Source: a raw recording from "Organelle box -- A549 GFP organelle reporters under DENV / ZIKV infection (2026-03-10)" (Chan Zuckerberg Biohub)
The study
Live A549 human lung adenocarcinoma cells, each well carrying one GFP-tagged organelle marker, were imaged in 3D every 6 h on a spinning-disk confocal: two uninfected wells, one Dengue-infected and one Zika-infected.

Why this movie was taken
It is one uninfected control field (well A1) among many fields with this marker, collected to compare with infected wells; it was not chosen for any event. Left panel: GFP-tagged NPM1, a nucleolus marker, as a maximum projection that may not span the cells' whole depth, shown with gamma 0.7 and fixed contrast; the brightest parts can saturate. Right panel: label-free phase of the same field, one plane, reconstructed from brightfield. No channel reports infection. Scale 0.353 µm per pixel, each panel about 210 µm wide. Only 4 frames, at 0, 6, 12 and 18 h after the first; filming began a few hours after virus was added to the infected wells. Cells can move, divide or detach unseen between frames. Bleaching, drift and focus are uncorrected. Fields of one well may overlap and are not independent replicates.

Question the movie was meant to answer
Without virus, what do the NPM1 signal and the cells' number, shape and position look like over 18 h, and does anything change?

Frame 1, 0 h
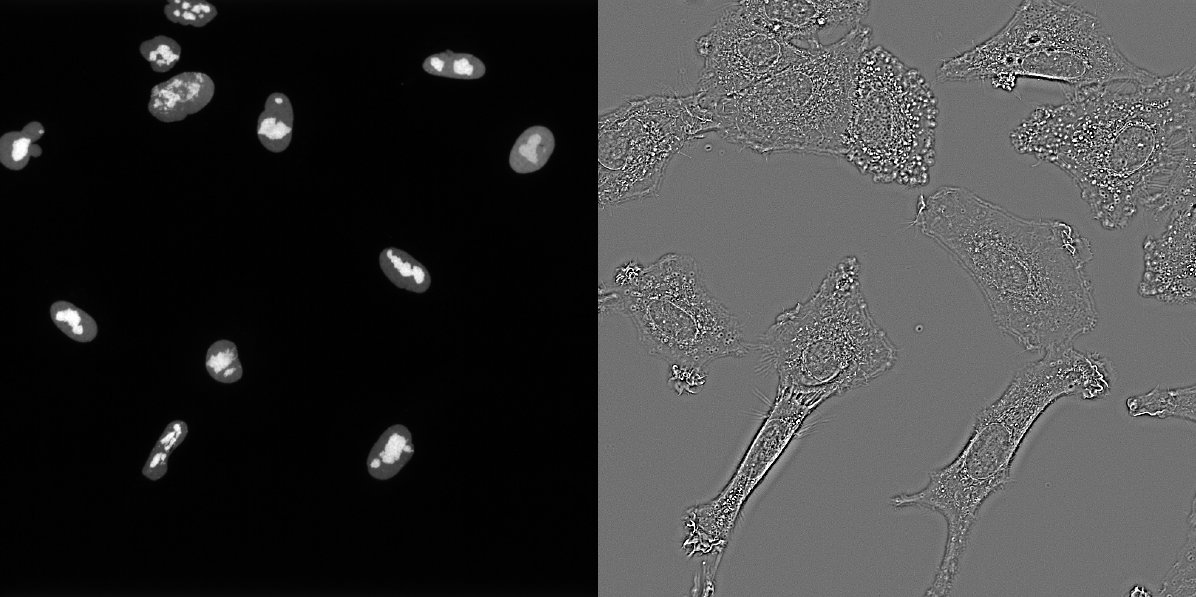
These A549 lung carcinoma cells carry GFP on NPM1, an abundant protein that concentrates in the granular outer component of the nucleolus, where ribosomal subunits are assembled. NPM1 also shuttles through the nucleoplasm, and in other cells it leaves the nucleolus when rRNA synthesis is blocked and disperses when nucleoli disassemble at mitosis. The marker therefore reports nucleolar organisation. This uninfected well sets the baseline for how nucleoli, cell number and cell shape vary without virus.

At the start, all twelve labelled nuclei are in interphase: each holds NPM1-rich nucleoli within a dimmer nucleoplasmic pool, the cytoplasm is nearly dark, and no cell is rounded for mitosis. The irregular, often fused nucleoli suggest active ribosome production, though shape alone cannot prove it. The cells already differ widely. Some nuclei hold one large nucleolar mass, and one large nucleus near the top-left cluster has many ragged pieces. One nucleus toward the right divides its NPM1 differently: its nucleolus is only about twice as bright as its nucleoplasm, against roughly three to five times in most others, yet its total signal is ordinary. It therefore holds a larger nucleoplasmic share rather than less NPM1, for a reason this frame cannot show. Several nuclei are indented or lobed, and one at the left edge bears small buds, so irregular nuclei exist here without infection.

The cells are sparse and attached, some broadly spread and others spindle-shaped with long tails and ruffled ends, which suggests migration and leaves open space to move or divide into.

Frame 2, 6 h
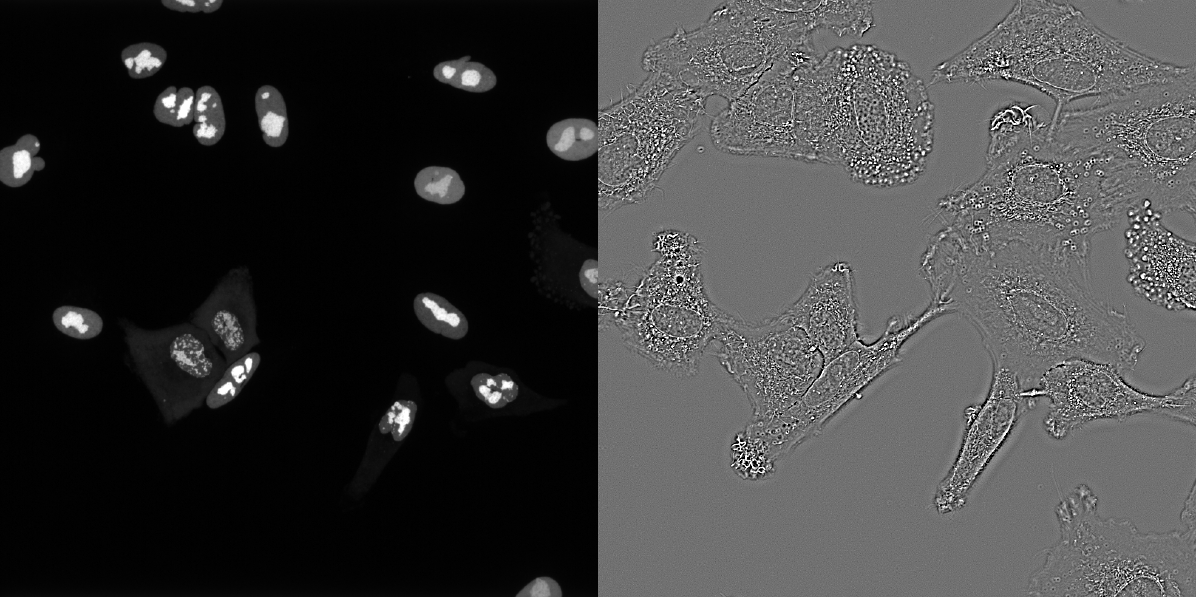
The population is cycling: at least two cells, and probably three, divided within these 6 h, although no mitotic figure was caught. The single nucleus left of centre has been replaced by a close pair with NPM1 in fine speckles and a faint pool in the cytoplasm. In other cells, NPM1 disperses at mitosis, then gathers in prenucleolar bodies and returns to the nucleus, so these are probably daughters in very early G1. A pair replacing the lower-right nucleus still has cytoplasmic NPM1 but already compact nucleoli, suggesting an earlier exit. The large ragged nucleus has become two smaller ones with compact nucleoli and dark cytoplasm, so its raggedness may have been a late G2 or prophase state rather than stable variation.

Labelled nuclei rise from 12 to 18; about half the gain is cells entering at the edges. One of these, at the right edge, also has cytoplasmic NPM1. Non-dividing cells kept their nucleoli while moving, and the nuclear buds at the left edge persist.

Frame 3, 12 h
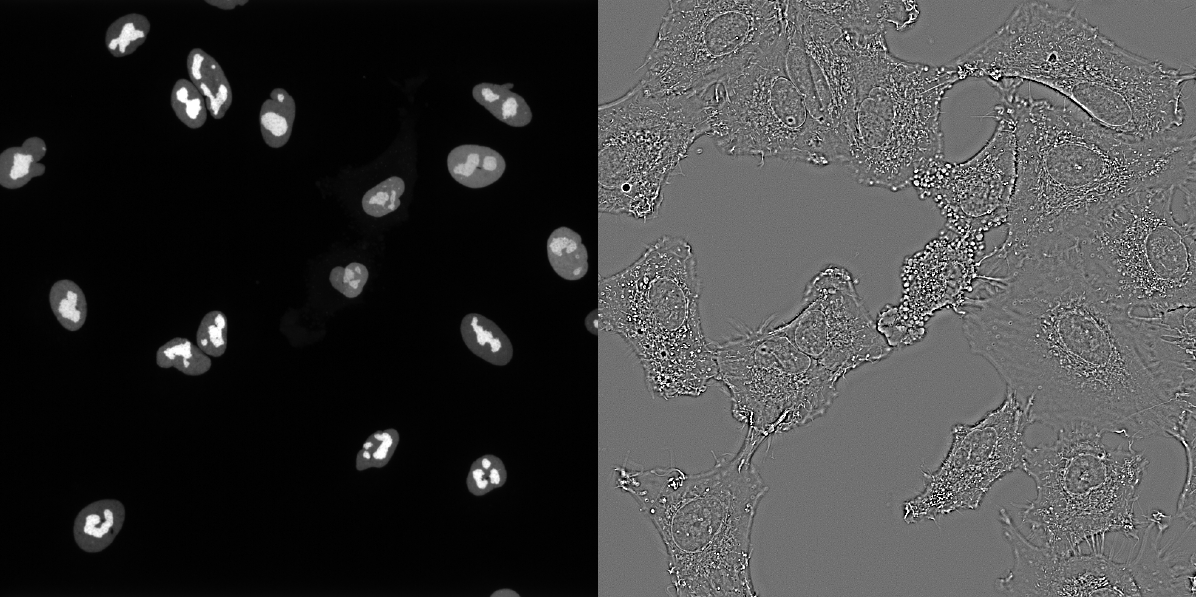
The daughters born in the last interval have finished rebuilding their nucleoli. The speckled pair left of centre now has large compact nucleoli and dark cytoplasm, which supports the early-G1 reading: prenucleolar material has been gathered into a few bodies as rRNA synthesis presumably resumed, and NPM1 has been re-imported. The lower-right pair has also cleared its cytoplasmic NPM1, and so has the right-edge cell, which has probably moved fully into view.

Another division has probably occurred unseen. Two small nuclei in neighbouring cells right of centre have faint cytoplasmic NPM1, about 3% of the nucleoplasmic level against about 20% in the speckled pair at 6 h, and already distinct nucleoli, so they have likely been out of mitosis longer than that pair had. Their nucleoli are only about twice as bright as the nucleoplasm, a partition shared by few cells. The likely mother is the nearby nucleus with this partition and a single irregular nucleolus at 6 h, because it is gone while its neighbour with two nucleoli and a small dark gap between them is still recognisable. The partition thus probably passes through mitosis.

Labelled nuclei rise only from 18 to 20, one of them at the right edge. The spindle cell beside the speckled pair probably crawled to the lower left. Other nuclei keep compact nucleoli, and the left-edge buds persist, so without virus NPM1 redistribution here still tracks division.

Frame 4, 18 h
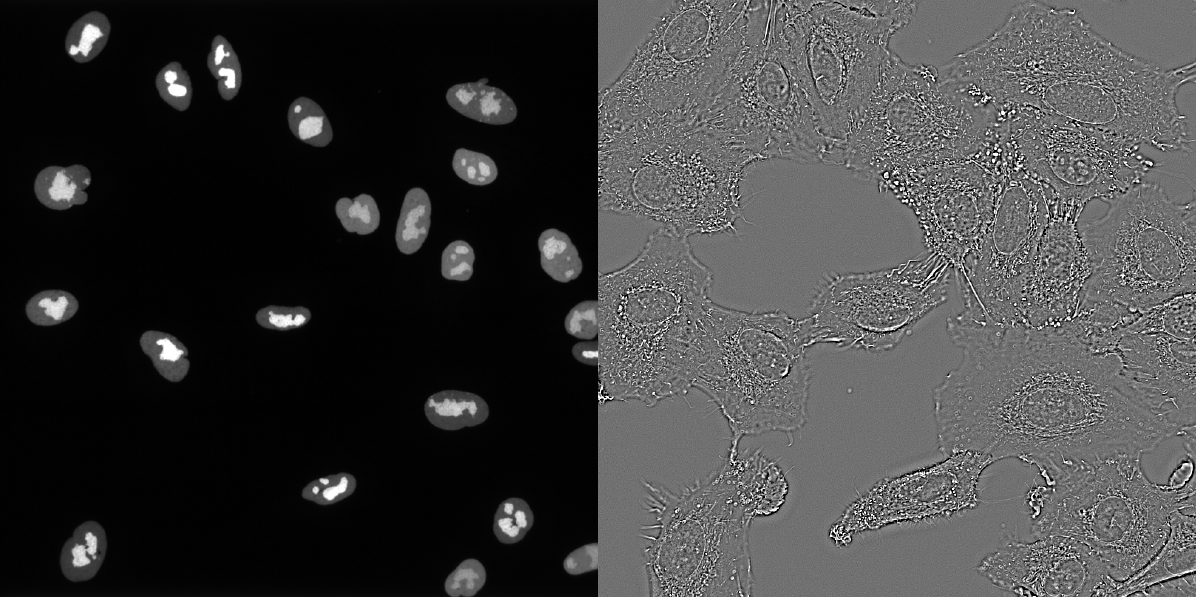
The culture keeps cycling and spreading, and every labelled nucleus is in interphase with NPM1-rich nucleoli and dark cytoplasm. The two daughters right of centre have cleared their cytoplasmic NPM1 and enlarged, from about 150 and 120 to 220 and 175 µm², and the separate nucleolar pieces in each now form one continuous mass. This fits G1 growth and nucleolar fusion, and supports a recent division.

The large two-nucleolus nucleus near them has probably divided early in this interval: two smaller nuclei with several compact nucleoli now lie nearby, though an incoming cell remains possible. Both keep its low partition, with nucleoli about twice as bright as the nucleoplasm. The labelled count rises from 20 to 22, partly through edge traffic.

The sisters left of centre have separated, one crawling rightward as an elongated cell. Two large nuclei on the right have broader, more ragged and less intense nucleoli, but their total NPM1 signal has not fallen and their nuclear outlines have grown to about 265 and 240 µm². The protein has spread out rather than been lost, as flattening or an approach to mitosis could cause; a focus effect is not excluded.

Over 18 h without virus, nuclei rise from 12 to 22, cells grow from covering a little under half of the field to about three quarters, and NPM1 enters the cytoplasm visibly only around likely divisions, apart from one edge cell of unknown history at 6 h.

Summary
NPM1 concentrates in the nucleolus, where it helps assemble ribosomal subunits. Its position follows the cell cycle: in other cells it disperses at mitosis, partly onto the chromosome surface (PMC4032110), then collects in prenucleolar bodies and re-enters the daughter nuclei. At 0 h all twelve labelled A549 nuclei were in interphase, with NPM1-rich nucleoli and dark cytoplasm. By 6 h at least two, probably three, cells had divided. One pair left of centre carried fine NPM1 speckles and a faint cytoplasmic pool, as expected of very early G1, while a lower-right pair already had compact nucleoli. By 12 h both pairs had rebuilt nucleoli and cleared their cytoplasm, and two nuclei right of centre, probably new daughters, still had faint cytoplasmic NPM1. By 18 h these had cleared it and enlarged, and a neighbouring cell had probably divided. Meanwhile cells crawled, spread and filled open space, and sisters separated. Mitosis itself was never caught, so the divisions are inferred.

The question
Without virus, labelled nuclei rose from 12 to 18, 20 and 22 through division and edge traffic. Cells stayed attached, moved, formed more contacts and went from covering a little under half of the field to about three quarters, with no obvious death. Cytoplasmic NPM1 appeared in likely post-mitotic cells at 6 and 12 h, plus one right-edge cell at 6 h of unknown history, and was gone by 18 h. Nucleolar form also varied in interphase: two large nuclei on the right looked ragged and less intense at 18 h, although their total signal had not fallen. Some nuclei, here and in another uninfected well, keep a larger share of NPM1 in the nucleoplasm throughout. The answer is partial. All four frames show the trends, but 6 h intervals hide mitosis, parentage and detachment, and one field cannot represent the well. Cytoplasmic NPM1, raggedness, pale nucleoli or lobed nuclei alone should not be read as infection.

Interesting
1. How NPM1 divides between nucleolus and nucleoplasm may be inherited. In some nuclei the nucleolus is only about twice as bright as the nucleoplasm, against about 2.6 to 6.5 times in other interphase nuclei, while total signal per nucleus is at most modestly lower. Such nuclei number one of 12 at 0 h and eight of 22 at 18 h, partly through edge traffic, and they also occur in another uninfected well. Four at 18 h probably descend from two cells, whose daughters kept the ratio, which fits sublines differing in the tagged protein or its nucleolar partners better than passing stress. The two classes are clear; inheritance is moderately certain, the cause a guess. Imaging every 10 minutes, with isolated clones and total NPM1 staining, would test it.

2. Some nucleolar layouts persist without fusing. One upper nucleus keeps a large nucleolus and a small separate one through all four frames, even as the cell moves. Chromatin anchoring could hold them apart. Persistence is fairly certain, the cause a guess. Labelling rDNA, or tracking after chromatin or actin perturbation, would test it.

3. Nuclear buds may be long-lived. The left-edge nucleus keeps its buds through 18 h, one with an NPM1 spot at its tip; the upper-right nucleus has a small bump at 0 h that becomes a clear protrusion from 6 h. Weak lamina or chromosome missegregation could explain this. Shape is clear, cause unknown. Lamin and DNA staining, with rDNA FISH, would separate buds from micronuclei.

